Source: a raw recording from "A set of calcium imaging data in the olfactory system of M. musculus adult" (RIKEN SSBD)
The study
In vivo two-photon calcium imaging of the adult mouse olfactory system, from sensory neurons and their axon terminals to mitral/tufted (M/T) cells. The collection was made to compare activity during nasal airflow (natural breathing, artificial sniffing or continuous flow) and during odors at several dilutions.

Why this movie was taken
It is one of repeated trials at airflow rates 50, 100 and 200 in the same field; here rate 200 (probably mL/min), field posterior1, trial 3. GCaMP (variant not recorded) in M/T cell dendrites in glomeruli reports calcium. Both panels show the same 509 x 509 µm field, 1.99 µm per pixel. Left: fluorescence, gray. Right: dF/F against the mean of 0-9 s; black no change, red +30%, yellow +80%, white +150% or more, blue -25%, cyan -50%. 104 frames, 0.429 s apart, 0.0 to 44.2 s from the start of the recording. Stimulus times are not recorded; onset at about 13 s is inferred from other sampled trials in the series, and the end is unknown. Frames are 3-frame running means, spatially smoothed, without motion or bleaching correction; sniffs cannot be resolved, and fast flicker or banding may be aliasing.

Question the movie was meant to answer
Does the calcium signal of M/T cell dendrites change with nasal airflow at this rate, and if so where, when and in which direction?

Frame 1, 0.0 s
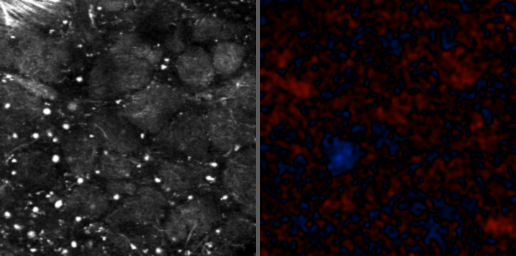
The dorsal olfactory bulb is being viewed at its glomerular layer, where mitral and tufted (M/T) cells spread their apical dendritic tufts. Each rounded, faintly GCaMP-filled territory, roughly 60-100 µm across, is probably one glomerulus, with darker gaps between them where cell bodies and vessels would lie. From other work, sensory axons expressing the same odorant receptor converge on a glomerulus and release glutamate onto these tufts, while periglomerular and short-axon cells inhibit both sides of the synapse. Many sensory neurons also respond to the mechanical force of air, so odorless flow can excite some glomeruli and, through lateral inhibition, may suppress others. The experiment asks which way each one goes at rate 200.

The dendrites are now at rest, before the inferred onset. Most glomeruli sit close to their own baseline, with weak, patchy deviations that are mostly noise. One glomerulus left of centre is clearly below its 0-9 s mean across its whole area, so its tufts probably share a fluctuating input, such as breathing, and should be more active later in the baseline. A few others are slightly above theirs. The intense small spots show no matching dF/F signal, so they are probably not active dendrites; they may be autofluorescent deposits or overfilled processes.

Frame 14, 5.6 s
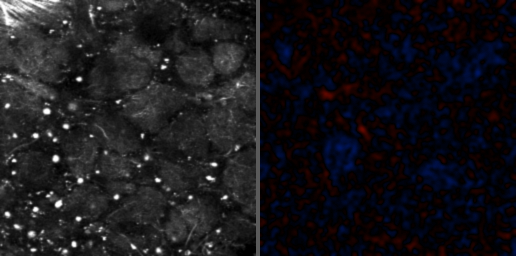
The M/T dendrites are still in their pre-airflow state, and individual glomeruli fluctuate around baseline without a lasting shift. The tuft left of centre, low at first, rises about 6% above its mean at 1.7-2.1 s, returns close to it, and is about 4% low again at 5.6 s. It does so across most of its territory, which supports the earlier idea that its dendrites share an input. The large glomerulus toward the upper left follows a different course: part of it dips at 1.7 s, it rises by 4-5% at 3.9-4.7 s and has faded by 5.6 s. A single field-wide brightness change therefore cannot explain both. Local sensory drive and periglomerular inhibition probably differ between them.

Yet at 5.6 s a glomerulus below and right of the centre and the round upper-right pair are also 3-4% low, so a weak shared component, perhaps aliased breathing, seems to ride on the local swings.

The thin process near the centre showed adjacent gain and loss at 3.9 s, more like slight tissue movement than calcium entry, so its small gain now is doubtful. These weak swings set the level that an airflow response must exceed and outlast.

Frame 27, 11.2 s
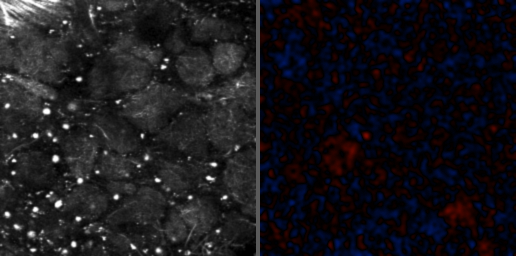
The M/T dendrites are still showing only brief, glomerulus-specific activity before the inferred onset, with no lasting shift. The tuft left of centre moves from below its mean at 5.6 s to clearly above it at 8.6-9.4 s, then has largely fallen by 10.3 s and is weakly raised again now. This rise is its strongest so far and fits the earlier expectation that it would be more active later in baseline. Its neighbour toward the centre joins weakly at 9.4-10.3 s.

A lower-right glomerulus rises at 8.6 s, loses the gain by 9.4 s, and is raised again at 11.2 s in part of its tuft. The two are therefore not locked together. Each probably receives its own intermittent receptor input or local bursts, although aliased breathing at different phases remains possible. The large upper-left glomerulus instead dips weakly at 6.4-7.3 s and again now.

The thin central process again shows paired gain and loss, supporting slight movement.

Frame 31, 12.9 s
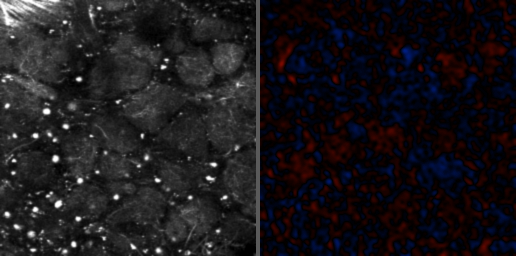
The M/T dendrites still show only baseline-sized activity, close to the inferred onset near 13 s. The lower-right tuft loses its gain by 12.0 s, and the one left of centre weakens. The glomerulus toward the centre drifts from about 2% to 4% above its mean over 12.0-12.9 s, the inner of two round upper-right glomeruli rises by about 3% at 12.4 s, and a dim one near the left edge by about 4% at 12.9 s. Meanwhile, a glomerulus below and right of the centre falls 3-4% below its mean.

These opposite drifts could be the first leak of an airflow response through the frame averaging, but they are no larger than the swings at 5.6 and 8.6-9.4 s, when several tufts also moved at once. Flow-driven glutamate release would be expected to raise calcium in some tufts, while periglomerular and short-axon inhibition, or lost tonic drive, could lower it in others; neither is shown yet. Separate spontaneous receptor input remains the simpler reading. The adjoining gain and loss at the upper-left glomerulus's edge looks more like tissue movement.

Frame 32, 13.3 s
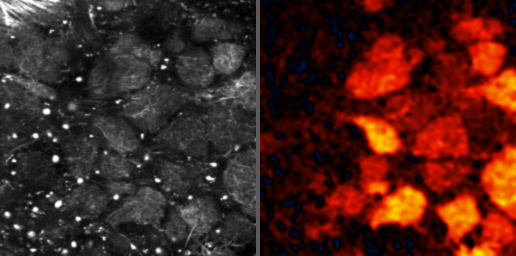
The M/T dendrites now respond strongly, with calcium rising in many glomeruli within one frame step (0.43 s). Tufts near the centre, at lower centre, at lower right and along the right edge gain roughly 50-60%, far above the baseline swings of under 10%. Others rise by about 20-40%, including the large upper-central glomerulus. Because each frame averages three, the underlying jump is probably larger still.

Each gain fills a territory and stops at its border, while the gaps stay dark, so synchronous calcium entry explains it better than movement. Flow probably drives a volley of receptor-neuron glutamate, amplified by external tufted cells. Odor traces or a sniff at onset remain possible. Left-side glomeruli barely change, and the inner round upper-right one lags its bright neighbour, so input is glomerulus-specific; in other work, airflow also drove only about half of glomeruli, with amplitudes that differed between them [PMC13116878].

The glomerulus below and right of the centre, slightly low at 12.9 s, is now raised by about 20%, so its dip was not flow-driven suppression. No clear inhibition is visible.

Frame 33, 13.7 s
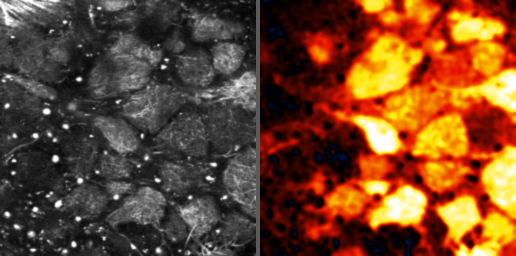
The M/T dendrites are still being recruited, and calcium climbs further in nearly every glomerulus that had responded. The teardrop-shaped tuft near the centre goes from about 60% to 140% or more, the lower-central one to about 130%, and the large upper-central one from about 30% to 80%. Because averaging spreads a step over three frames, this further doubling fits an abrupt volley as well as a gradual build-up.

Kinetics differ between glomeruli: one at the upper-right border goes from about 25% to 100% and overtakes the round one below it, which reaches only about 65%, probably because receptor input or periglomerular inhibition differs. The top-edge tufts and a small upper-left one join, so the left side is not wholly unresponsive. A small tuft beneath the teardrop also rises, to about 40%.

The tuft left of centre, active in baseline, stays near its mean while its neighbours rise, so it shows neither clear excitation nor inhibition. The process tapering from the teardrop tuft brightens too, probably a dendritic trunk. Many gaps are now mildly raised, perhaps from out-of-focus dendrites.

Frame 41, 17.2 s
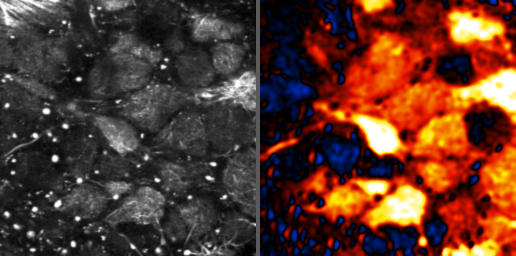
The M/T dendrites pass from shared recruitment to glomerulus-specific adaptation. Calcium peaks at about 14.2-15.0 s, then responses diverge. The teardrop tuft and the right-edge glomerulus stay near 145-150%, although this display limit could hide some decline, and the upper-right border one slips only to about 125%. The large upper-central glomerulus falls from about 140% to 40-50%, while the triangular one below it peaks at the same time, holds about 0.5 s longer, then falls too. The lower-right tuft drops from about 140% to 55% by 15.4 s and 30% by 16.3 s. Such different decays exceed what a common GCaMP off-rate would give; receptor adaptation and periglomerular inhibition, including presynaptic inhibition, are probable causes.

Suppression now looks likely: the tuft left of centre slips below its mean after 15.0 s and is about 5% low across its territory from 15.9 s. The small tuft beneath the teardrop reverses from a gain of about 50% at 14.2 s to 4% below its mean. The dim inner round upper-right glomerulus loses its 45% gain but only reaches baseline, with patches below it. Lateral inhibition or lost spontaneous drive could explain the losses; sharpening fine processes suggest a slight focal shift, so left-edge losses are less certain.

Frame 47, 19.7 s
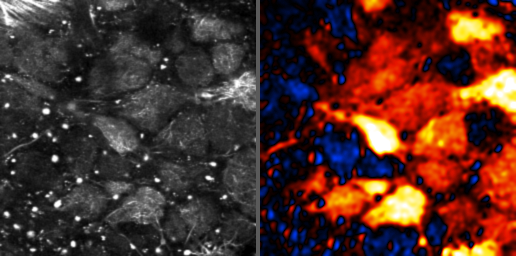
The M/T dendrites interrupt their decline: after a low point near 18 s, many tufts regain some calcium together. The lower part of the large upper-central glomerulus and the triangular tuft climb to about 48% at 18.4-18.9 s, and tufts at lower left and along the lower right edge peak by 19.3 s. The lower-central tuft falls from about 130% to 92% at 18.4 s, then rises to almost 120% at 19.7 s, roughly a second behind the triangular one, which is already back near 32%.

A rise needs renewed calcium entry, so slow GCaMP decay alone cannot explain the persistence; air is probably still flowing. Because the wave touches glomeruli across the field, a shared, modulated input such as breathing, slowed by aliasing, is more likely than separate local bursts. Adaptation and presynaptic inhibition probably set the decline beneath it: the upper-right border glomerulus falls steadily from about 125% to 90%, while the teardrop and right-edge tufts stay above 130%.

The tuft left of centre is now about 9% below baseline, and the small one beneath the teardrop is 8% low across its territory, strengthening the case for sustained suppression.

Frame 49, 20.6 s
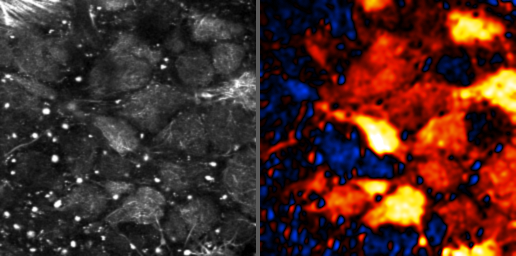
The M/T dendrites resume their uneven decline, now including tufts that had held near the display limit. The teardrop tuft falls from about 133% to 119%, and the right-edge glomerulus from 130% to 104%. The lower-central and triangular tufts also lose gain. The upper-right border glomerulus, by contrast, falls only from about 92% to 86%, so bleaching or a uniform brightness change is an unlikely explanation. Receptor adaptation, presynaptic inhibition of glutamate release or a trough in a shared drive are more probable causes.

The round glomerulus just below that steady one loses its modest gain, from about 20% to 6%, with small patches below baseline that are too weak to call suppression. In the large upper-central glomerulus, the lower part's advantage fades, so its earlier brightening was only transient.

The tuft left of centre and the small one beneath the teardrop stay 8-9% low, while the dim inner round upper-right one is only patchily below its mean. With excitation fading but suppression not recovering, airflow is probably still on, although slow recovery after its end cannot be excluded.

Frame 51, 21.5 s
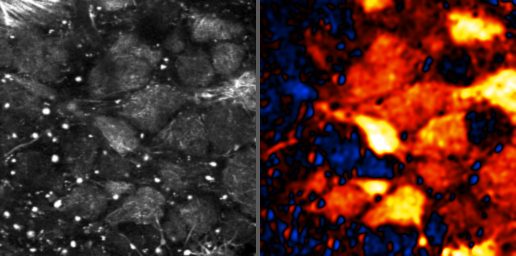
The M/T dendrites regain calcium together for a second time. The triangular tuft near the centre rises at both frame steps across most of its territory, from about 21% to 38%. The large upper-central glomerulus goes from about 27% to 35%, the one right of the teardrop from 41% to 48%, and the upper-right border, top-edge and right-edge glomeruli each gain about 5-10 points. The teardrop tuft stops falling near 120%. The lower-central tuft instead drops from about 100% to 80%, as it also lagged during the wave near 19 s.

A rise this late needs renewed calcium entry, so slow GCaMP decay alone cannot explain the persistence. The triangular tuft's 17-point gain is several times its own baseline swings, and the fine tissue position does not shift with it, so noise or movement is unlikely. Since tufts across the field rise within 0.9 s, a shared drive, such as successive breaths sampled by a slow scan, fits better than separate external tufted-cell bursts.

The tuft left of centre and the small one beneath the teardrop stay about 6% and 9% low, so the wave does not lift their suppression.

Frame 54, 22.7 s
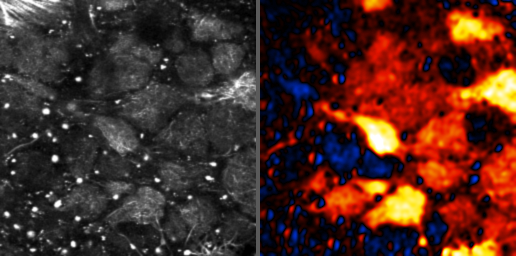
The M/T dendrites let the second wave pass: the triangular tuft, the large upper-central glomerulus and the one right of the teardrop lose calcium together, mostly after 21.9 s. The first two drop from about 35-40% to 20-25%, and the third from about 48% to 37%. The renewed entry at 21.5 s was therefore short-lived.

A smaller glomerulus just below this group, right of and below the teardrop, goes the other way, rising from about 30% to 40%, and the lower-central tuft climbs from about 80% to 96%. The small tuft above the lower-central one meanwhile loses about a quarter of its gain. Opposite trends in neighbours argue against bleaching or a common brightness change. The lower-central tuft again peaks about a second after the triangular one, and about 3 s after its own previous peak, so these trends may be one modulated drive reaching glomeruli with different delays. Aliased breathing is a likely source, and intermittent receptor drive with lateral inhibition remains possible.

The teardrop and right-edge tufts hold at about 110-120%, and the tuft left of centre and the one beneath the teardrop stay 6-7% low. Airflow is probably still on.

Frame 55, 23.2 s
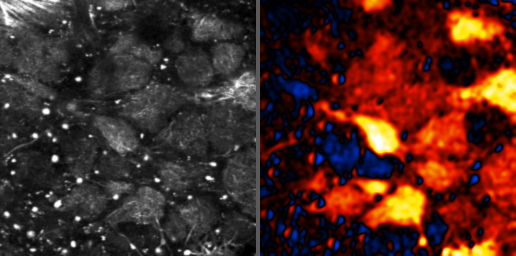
The M/T dendrites split over this single step: the weak responders are steady while the strong ones slip. The triangular and large upper-central tufts have stopped falling at about 21-23%, and the glomerulus right of the teardrop and the smaller one beneath it hold about 36% and 43%. The lower-central tuft, however, drops from about 96% to 82%, the right-edge one from 110% to 97%, and the teardrop from 121% to 113%.

Roughly 10 s after the inferred onset, the steady tufts fit continuing receptor input balanced by adaptation and presynaptic inhibition, because GCaMP decay alone should lower them all. The losses in the strong tufts could be another trough of the shared modulation or the start of a fall in drive; one step cannot tell.

The tuft left of centre and the one beneath the teardrop remain 6-8% low across their territories, directly beside strongly active dendrites. That sharp contrast fits glomerulus-specific suppression, but cannot separate lateral inhibition from lost spontaneous drive. The dim inner round upper-right tuft is only patchily low, close to noise.

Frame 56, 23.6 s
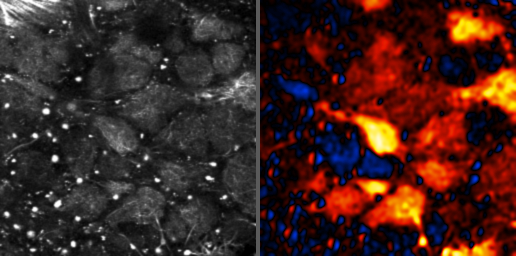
The M/T dendrites now lose calcium in many raised glomeruli in one step, extending the losses that began in the strong tufts at 23.2 s. The lower-central tuft drops from about 82% to 57% across most of its territory, the right-edge one from 97% to 68%, and the one at the lower right corner roughly halves its modest gain. The teardrop and the glomerulus right of it weaken too.

This shared decline, about 10 s after the inferred onset, could be the first sign that airflow is ending and receptor glutamate release is dropping. A pause in input or aliased breathing could look the same, although this fall is already broader than the troughs near 18 and 20.6 s. The small tuft above the lower-central one and the small glomerulus right of and below the teardrop hold their gain, and the process leaving the lower-central tuft, probably a dendritic trunk, stays bright, so a uniform dimming cannot explain everything.

The tuft left of centre and the one beneath the teardrop stay low, so suppression has not yet lifted.

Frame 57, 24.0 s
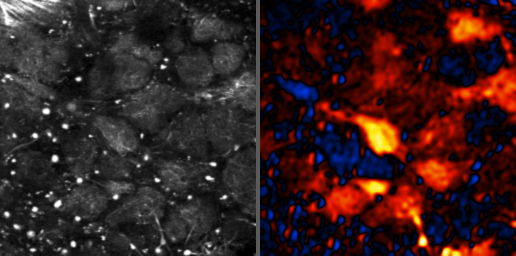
The M/T dendrites now lose calcium quickly but selectively, which strengthens the idea that airflow is ending or its drive is dropping. The lower-central tuft falls from about 57% to 31%, the right-edge glomerulus from 68% to 35%, and the upper-right border one loses about a third of its gain. The glomerulus right of the teardrop fades to about 17%. These falls continue from 23.6 s and outpace the earlier slow adaptation, so receptor glutamate release has probably dropped while GCaMP unbinds calcium.

The small glomerulus right of and below the teardrop and the small tuft above the lower-central one keep their gain, and the teardrop loses only about a fifth, so a uniform dimming cannot explain the falls. Residual receptor input or slower calcium clearance may sustain them.

The lower-right glomerulus slips patchily below baseline, perhaps because inhibition outlasts excitation, but this is still near noise. The tuft left of centre and the one beneath the teardrop stay low, so suppression has not lifted with the falling excitation.

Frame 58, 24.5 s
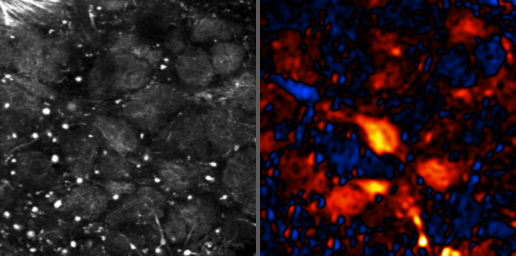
The M/T dendrites keep losing excitation, and suppression may just be starting to lift, which makes an end or sharp drop of airflow drive more likely. The right-edge tuft falls from about 35% to 8%, the upper-right border one from 43% to 15%, and the lower-central, triangular and right-of-teardrop tufts approach baseline. Falls this fast fit receptor glutamate release stopping while GCaMP unbinds calcium.

The tuft left of centre and the one beneath the teardrop become less negative by only 1-2 points, so their recovery needs confirmation. The large upper-left glomerulus and one at lower left continue a slow gain to about 7-11%, and a small patch at the left edge reaches about 17%, beyond its baseline swings. Withdrawal of lateral inhibition, or returning spontaneous drive, could explain these rises as excitation ends.

Offset is not uniform: the teardrop weakens but keeps about 57%, the small tuft above the lower-central one 65%, and two smaller lower glomeruli about 30%, perhaps through lingering input. The two round upper-right glomeruli become about 4-6% low, so inhibition may outlast excitation there, though slight field-wide dimming could contribute.

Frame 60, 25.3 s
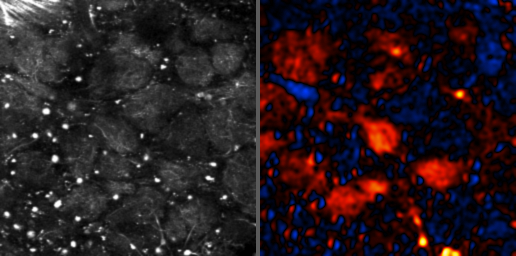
The M/T dendrites are moving into an offset state: even the longest-lasting excitation now decays, while suppression is mostly lifting. The teardrop tuft loses gain at both frame steps, from about 57% to 33%, its tapering process fading too, and the small tuft above the lower-central one falls from 65% to 38%. Their late decline fits residual receptor input ending, or slower calcium clearance, after airflow drive dropped. The upper-right border glomerulus nears baseline, yet the two smaller lower glomeruli keep about 20-25%, so offset still differs between glomeruli.

The tuft beneath the teardrop reaches baseline, the one left of centre is only about 2% low, and the inner round upper-right glomerulus recovers while its outer neighbour stays 8% low. The large upper-left glomerulus rises across most of its territory to about 12%, its lower-left neighbour to 13% and the left-edge patch to about 22%, all beyond their baseline swings. The same rises follow the fall of excitation in the other trials at this rate, so they are an offset response rather than a chance swing; released inhibition is a likely cause. The triangular tuft dips weakly below baseline, perhaps through outlasting inhibition.

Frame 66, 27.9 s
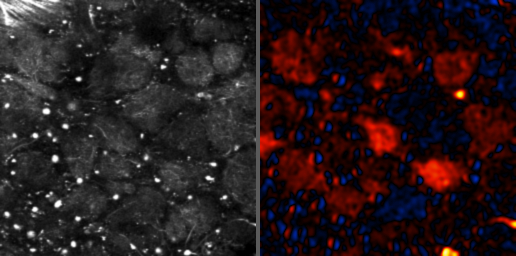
The M/T dendrites are returning toward their resting state, each glomerulus at its own pace. The small tuft above the lower-central one and its lower-left neighbour fade from about 38% and 21% to 10-12%, mostly after 26.6 s. The teardrop slips only to about 24%, and the glomerulus right of it and lower holds near 25-30%. Ending receptor input explains the falls, but gains this long-lived probably need residual input or slow calcium clearance.

The lower-central tuft, once strongly excited, is 3-5% below baseline across its territory from about 26.2 s, perhaps through inhibition outlasting excitation, depressed transmitter release or slight dimming. In contrast, the offset response spreads: the inner round upper-right glomerulus and a dim one near the right edge rise to about 10%, the upper-left one holds about 10% and the left-edge patch about 25%, consistent with released inhibition or returning spontaneous input. The tuft left of centre fluctuates near baseline, so its sustained suppression has ended.

The lower trunk vanishes by about 26.6 s, while a thin process at the lower right edge and a compact spot at the tip of the right-edge glomerulus's process brighten strongly. The tissue does not jump sideways then, and these events recur in other trials at this rate, so delayed calcium in single dendrites is possible alongside a repeatable focal change.

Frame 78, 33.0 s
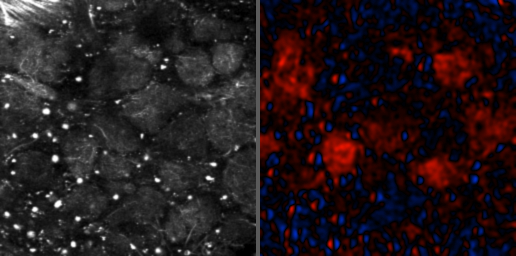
The M/T dendrites are moving from the offset response back to local, spontaneous-looking activity. The teardrop tuft, the slowest of the strong responders, holds about 15-20% until 31.3 s, then falls to roughly 7% by 32.2 s, so its long tail has nearly ended.

The glomerulus below and to its right behaves differently: it rises from about 28% to 35% at 28.8 s, falls to 20% by 31.3 s, rises briefly to 26% at 32.2 s and is near 14% now. Such rises need new calcium entry, so slow clearance alone cannot explain its persistence; intermittent receptor input or external tufted-cell bursts are likely.

The tuft left of centre, suppressed during airflow, becomes raised across its territory at 28.8 s and reaches about 15% by 33.0 s, higher and longer than its baseline swings. Other trials at this rate show a similar late rise, so rebound after lost inhibition or an after-effect of the flow is more likely than chance. The inner round upper-right and upper-left glomeruli also stay about 10% up. The lower-central tuft stays 3-5% low and only edges toward baseline, as do other formerly strong tufts, so slight dimming may contribute. The compact bright spot and the lower-right process fade too.

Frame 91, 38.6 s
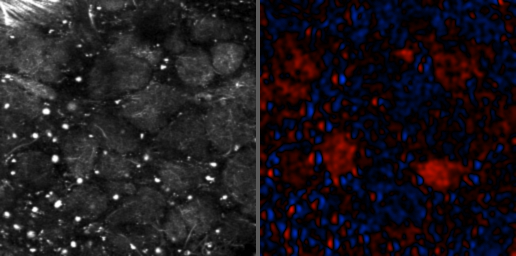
The M/T dendrites are mostly in spontaneous-looking activity, with the airflow excitation over. The teardrop tuft loses its last faint gain by 33.9 s. The glomerulus below and right of it drops to about 4% at 33.5 s, rebounds to about 19% by 36.0 s, dips to 8% at 37.3 s and rises again, while the tuft left of centre stays near 10%. Such renewed entry probably reflects intermittent receptor drive or external tufted-cell bursts; in the other trials at this rate this glomerulus also stays active, but its swings fall at different times, as spontaneous events would. The large upper-left glomerulus brightens weakly at 34.8 s along thin strands, then fades, so a slight shift could contribute.

The lower-central tuft remains about 4% low, and the large triangular tuft above and right of the teardrop is 2-3% low. These values are close to noise, and lingering inhibition, depressed release, bleaching or focal drift could explain them.

A compact spot beneath the inner round upper-right glomerulus brightens to about 55% at 36.9 s and has nearly gone by 38.6 s. It is the same spot that was bright at 25-28 s, at the tip of the right-edge glomerulus's process, so it is probably a dendritic process or cell body firing a second, local event.

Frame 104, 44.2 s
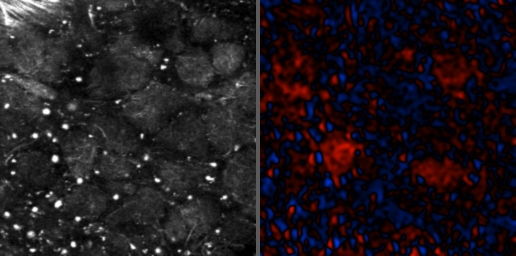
The M/T dendrites end the recording in local, spontaneous-looking activity, with no return of the shared airflow response. The glomerulus below and right of the teardrop falls from about 14% to 7% by 40.3 s, rebounds to 15% at 41.2-41.6 s, fades to 6% by 43.3 s and partly recovers. The tuft left of centre drops to about 3% at 42.0 s, then climbs to about 11% by the end while its counterpart stays low. This independence argues against a common brightness change and fits separate receptor drive or external tufted-cell bursts, although aliased breathing remains possible.

The large upper-left glomerulus holds about 7% at 39.9-40.3 s, then keeps gain mainly along a lower strand, so movement may contribute. The lower-central tuft reaches baseline at 39.5 s and 41.6 s with a weak dip between, within its baseline noise, so lasting inhibition there is doubtful.

Airflow probably caused glomerulus-specific excitation lasting about 10 s, with suppression in a few neighbours and a weaker rise in some of the less driven glomeruli as it ended; all were largely reversible. Without a recorded offset or an odor control, mechanical drive remains an inference.

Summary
Olfactory receptor neurons excite M/T dendritic tufts within each glomerulus, while periglomerular and short-axon cells inhibit them and their inputs. Before airflow, individual tufts showed brief calcium swings of under 10%, mostly local with a weak shared part. At 13.3 s, close to the inferred onset, many tufts gained 50-60% within one frame step, and the rise peaked at about 14.2-15.0 s, with some at or above 150%.

Responses then diverged. The large upper-central glomerulus fell to 40-50% by 17.2 s, while the teardrop tuft near the centre stayed near 120% at 22.7 s. Two partial recoveries, at about 18.4-19.7 and 21.5-22.7 s, passed through many tufts, so the drive was still on and probably modulated. The tuft left of centre fell below its mean after 15.0 s; the small one beneath the teardrop first rose by about 50%, then fell below its mean by 16.7 s. Receptor adaptation and local inhibition probably shaped these differences.

Calcium fell rapidly from 23.2 to 24.5 s in most raised tufts, probably because airflow drive ended. Suppression mostly lifted by 25.7 s, and glomeruli at the upper left, left edge and upper right rose by about 10-25% for several seconds. The teardrop decayed until about 34 s, and at 44.2 s only weak, local activity remained.

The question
Yes, the dendritic signal changes, mostly upward. Increases fill many glomeruli across the centre, right side and lower field, about two thirds of the field above 20% at the peak, starting at 13.3 s, clear at 13.7 s and lasting about 10 s; the left side responds weakly. The frames at 22.7 and 24.5 s show sustained excitation and then its collapse. A few tufts decrease, most convincingly the one left of centre and its neighbour beneath the teardrop, 5-9% low for about 8 s. Both decreases recur in the three other trials at this rate, and they end while the slight tissue displacement persists, so sideways movement does not explain them.

The movie answers where and in which direction clearly, but when and why only partly. Stimulus times are unrecorded, sniffs are unresolved, and nothing here separates mechanical drive from trace odor.

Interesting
1. The tuft left of centre is active in baseline, suppressed during the response and raised again by 28.8 s and at 44.2 s. Airflow may silence spontaneously active glomeruli through lateral inhibition, although strong lateral inhibition came from few surrounding glomeruli in other work [PMC6367436]. I am confident of the reversal, which repeats across trials, but not of the mechanism. Imaging its receptor terminals alongside the dendrites, with and without local GABA-receptor block, would separate inhibition from lost input.

2. Neighbouring tufts adapt and switch off at different speeds: the upper-central glomerulus fades early, while the teardrop outlasts the general offset by about 10 s. In single trials at rates 50 and 100 in this field, a similar area was recruited at onset, but at about 20-22 s only 4% and 11% of the field stayed above 20%, against about a third at rate 200. Flow rate may therefore set how long the response lasts more than where it starts. I am confident of the difference between tufts, less of the rate effect, and display saturation hides true peaks. Repeated trials with measured flow and receptor-terminal imaging would locate its source.

3. As excitation collapses, weakly driven glomeruli at the upper left and left edge rise above baseline, and they do so in all four trials at this rate. This may be an offset response to released inhibition. My confidence is good for the event and low for the cause, because a repeatable focal change could contribute. The glomerulus below and right of the teardrop also stays active afterwards, with swings at 28.8, 36.0 and 41.2 s whose timing differs between trials, perhaps external tufted-cell bursts. Faster imaging with respiration recording and motion correction would test both.

